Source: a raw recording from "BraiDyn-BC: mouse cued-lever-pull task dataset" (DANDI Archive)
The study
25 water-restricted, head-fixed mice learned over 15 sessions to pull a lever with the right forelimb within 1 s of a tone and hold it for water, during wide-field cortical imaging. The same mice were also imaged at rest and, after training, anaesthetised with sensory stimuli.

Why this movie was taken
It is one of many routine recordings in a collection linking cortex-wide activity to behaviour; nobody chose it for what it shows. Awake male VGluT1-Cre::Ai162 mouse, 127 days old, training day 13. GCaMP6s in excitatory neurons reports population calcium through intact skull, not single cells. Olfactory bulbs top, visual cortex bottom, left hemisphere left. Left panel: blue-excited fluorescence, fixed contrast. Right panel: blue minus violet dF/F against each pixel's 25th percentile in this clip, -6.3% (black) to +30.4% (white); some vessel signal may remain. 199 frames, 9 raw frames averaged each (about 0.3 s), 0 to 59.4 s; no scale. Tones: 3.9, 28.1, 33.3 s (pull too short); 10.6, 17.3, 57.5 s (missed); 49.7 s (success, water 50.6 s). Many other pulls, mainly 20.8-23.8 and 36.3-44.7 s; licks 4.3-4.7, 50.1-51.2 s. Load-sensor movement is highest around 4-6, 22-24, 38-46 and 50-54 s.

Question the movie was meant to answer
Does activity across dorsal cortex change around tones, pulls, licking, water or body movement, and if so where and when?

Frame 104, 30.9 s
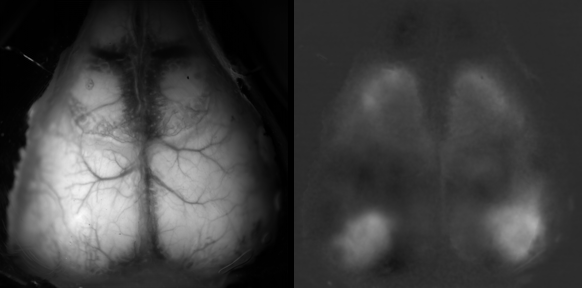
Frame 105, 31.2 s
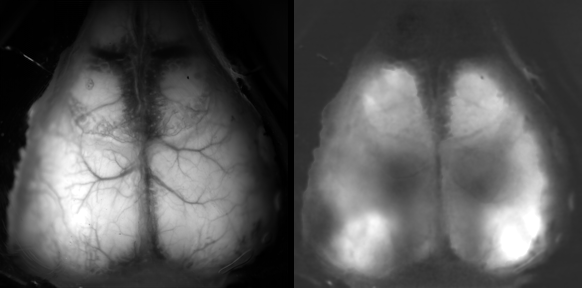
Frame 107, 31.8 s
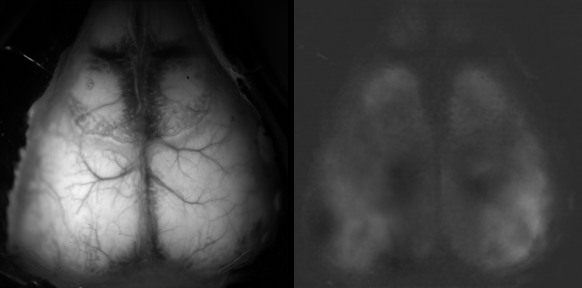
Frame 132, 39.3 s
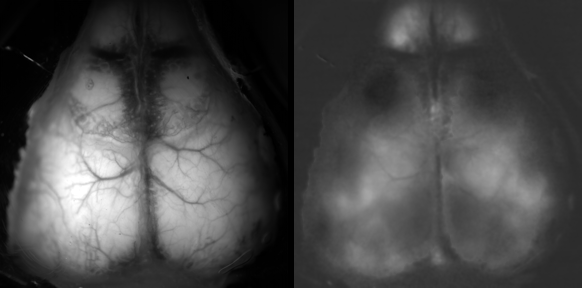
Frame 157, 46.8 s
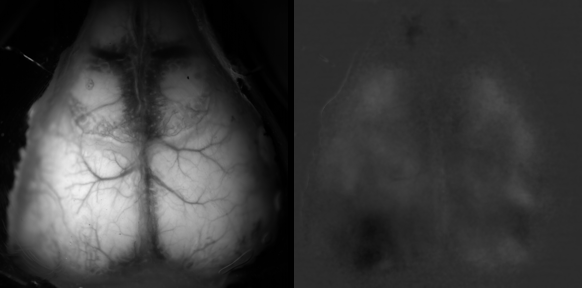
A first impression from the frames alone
Repeated timed sequence: frontal burst, visual dip, then visual or frontal-visual rise about 1.8 s later. The notes treat the bursts separately, but the spacing repeats. A frontal burst at 29.4 s, with a visual dip at 30.3-30.6 s, precedes the 31.2 s frontal-visual burst. The 55.5 s frontal burst, with visual cortex at the display floor, precedes the 57.3 s burst by the same 1.8 s. At the clip start, frontal activity with black visual foci (1.5 s) is followed by bright visual foci at 3.3 s, strongest on the right. A weaker version may be 15.3 s to the faint paired visual foci at 16.8 s. The 0.0 and 53.4 s maps are also alike (raised posterior sensory cortex and bulbs, low frontal cortex), so the first sequence may also follow movement. Inference: quiet cortex may run a reproducible front-to-back program, with visual rebound from shared silence. The 18.3 and 35.1 s bursts do not clearly follow it; pulling from 36.3 s may have interrupted the second.

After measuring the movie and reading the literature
Front-to-back burst sequence in one clip only
In this one-minute clip, 4 of 12 flare-ups in the front of a mouse's cortex were followed by a dip and then a flare in visual areas, more than chance in the clip that suggested the idea, but the pattern was no commoner than chance in four other awake movies (11 of 54) or one anaesthetised movie (2 of 14).

Three tests that this claim needs cannot be run here: the true violet channel, the eye and face videos, and other minutes of the same session. The test that could be run, repetition in other movies, came out against it.

The movie shows an awake mouse's dorsal cortex producing brief, strong, two-sided bursts. The reader noticed frontal bursts followed about 1.8 s later by frontal and visual bursts, with visual cortex dim between them.

The events are real. Frontal signal is 15% at 29.4 s; visual cortex dips to -2.6%, then reaches 26% at 31.2 s. Frontal cortex is at 18% at 55.5-55.8 s while visual cortex is at the display floor; both are bright at 57.3 s. A further case follows at 57.3-59.4 s. Raw blue fluorescence shows the same timings, no frames repeat, and reconstructed violet changes are small, so averaging, scaling or blood flow did not make them. Averaging does hide any order below 0.3 s.

In this clip the dip-then-rise pattern follows 4 of 12 frontal peaks, against 1.4 expected (p=0.01), and 0 of 12 in reverse. That favours the reader, but the criteria came from the same clip. Less tailored measures are negative: mean later visual signal p=0.19, visual peaks at 1.5-2.1 s in 3 of 15 (p=0.33), and 1 of 9 when still (p=0.71). The clip-start case runs into a pull, the 29.4 s burst follows a failed trial, and the 55 s dip starts before its frontal burst.

Elsewhere the sequence is no commoner than chance: 11 of 54 frontal peaks in four other awake movies against 12.9 expected (p=0.82), 2 of 14 under anaesthesia. What repeats is frontal and visual activity together within a frame or so: zero-lag correlation is positive in 6 of 6 movies, 5 of 6 in low-movement time. Separate peak-coincidence counts were significant in only 3 of 6, and in three movies visual cortex lags by one frame.

A broad asymmetry, with visual activity higher after than before frontal activity, has the same sign in 5 of 5 awake movies in corrected data. It is individually significant only in this one, is borderline without it, and is about zero at rest in raw blue.

The likeliest account is irregular ongoing bilateral bursts, a known phenomenon (PMC6510533). Published front-to-back calcium delays are at most 0.08 s, under anaesthesia, and absent awake (PMC5648115). Cause, rebound and any link to eyes or arousal are untested. A sequence specific to this mouse or day remains possible.

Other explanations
1) A directional front-to-back programme, perhaps confined to this mouse or session. For: 4 of 12, p=0.01, none time-reversed; asymmetry in main 0.37, p 0.01-0.02; pooled awake p 0.003-0.03 corrected. Against: 0 of 5 other movies for the sequence; no other movie is individually significant for asymmetry (p 0.07-0.47); without main p 0.02-0.10 corrected and 0.08-0.31 raw blue; main falls to p=0.058 without the two pairs; lagged lead itself pooled p 0.09-0.79; dip order inconsistent; the longest silence (32.4-33.6 s) gives V of only about 5%. 0.15.
2) Arousal or movement order. For: the 20.7 s burst runs into pulling; clip start runs into a pull; 29.4 s follows a pull. Against: omitting 20.4-24.5 s leaves the asymmetry; 55-57 s is low-movement. Sub-2 s movement untested. 0.12.
3) Eye movement, blink or whisking behind the visual bursts: untested; compatible with the main explanation, so not counted against it.
4) Aberrant GCaMP events (PMC5604087): >10% dF/F, bilateral, anterolateral, >0.1 Hz fit; varying maps and the authors' statement (Fig. S2a,b) do not; 0.3 s averaging cannot measure width. 0.05.
5) Blood flow, scaling, splicing: <0.03.

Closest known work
Nearest opened: PMC6510533 (passages): large bilateral ongoing calcium and voltage fluctuations across mouse cortex without stimuli or overt behaviour. Same: the kind of burst seen here. Differs: no frontal-visual 1.8 s order in passages read.
PMC5648115 (passages): GCaMP delta-band activity, somatomotor before visuoparietal under anaesthesia by at most 0.08 s, absent awake. Same: front-before-back question. Differs: about 20 times shorter lag; the one anaesthetised movie here gave no asymmetry (0.02).
PMC5604087 (passages): epileptiform events in some GCaMP6 lines; see rivals.
PMC9722264, PMC11136495, PMC12776408 (not opened, search abstracts): silence/burst states, motifs, quasi-periodic patterns; related in kind.
Left as new: only the in-clip 1.5-2.1 s sequence and the broad asymmetry, neither established.

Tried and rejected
Event-triggered averages with circular shifts; peak matching, all and quiet-only; cross-correlation with phase-randomised surrogates; four filter widths, corrected and raw blue, leave-event-out, injected control; dip-then-rise counts forward and time-reversed, quiet-only zero-lag, and shuffled burst pairs. My first draft called the pair chance and not real; a check weakened that, since the in-clip count exceeds its null, so I now say only that it did not generalise. Resting rebound-minus-dip p=0.05 was one of six such tests and its dip-then-rise count is p=0.25. Not run for lack of data: violet channel, eye/face video, held-out minutes of this session. Data limits: nine-frame averaging hides order below 0.3 s, so 'together' means within one frame; the floor clips only the dips; 60 s per clip gives few events; percentile baselines and hand-placed ROIs, but the raw blue panel shows the same timings, so processing did not create the bursts.

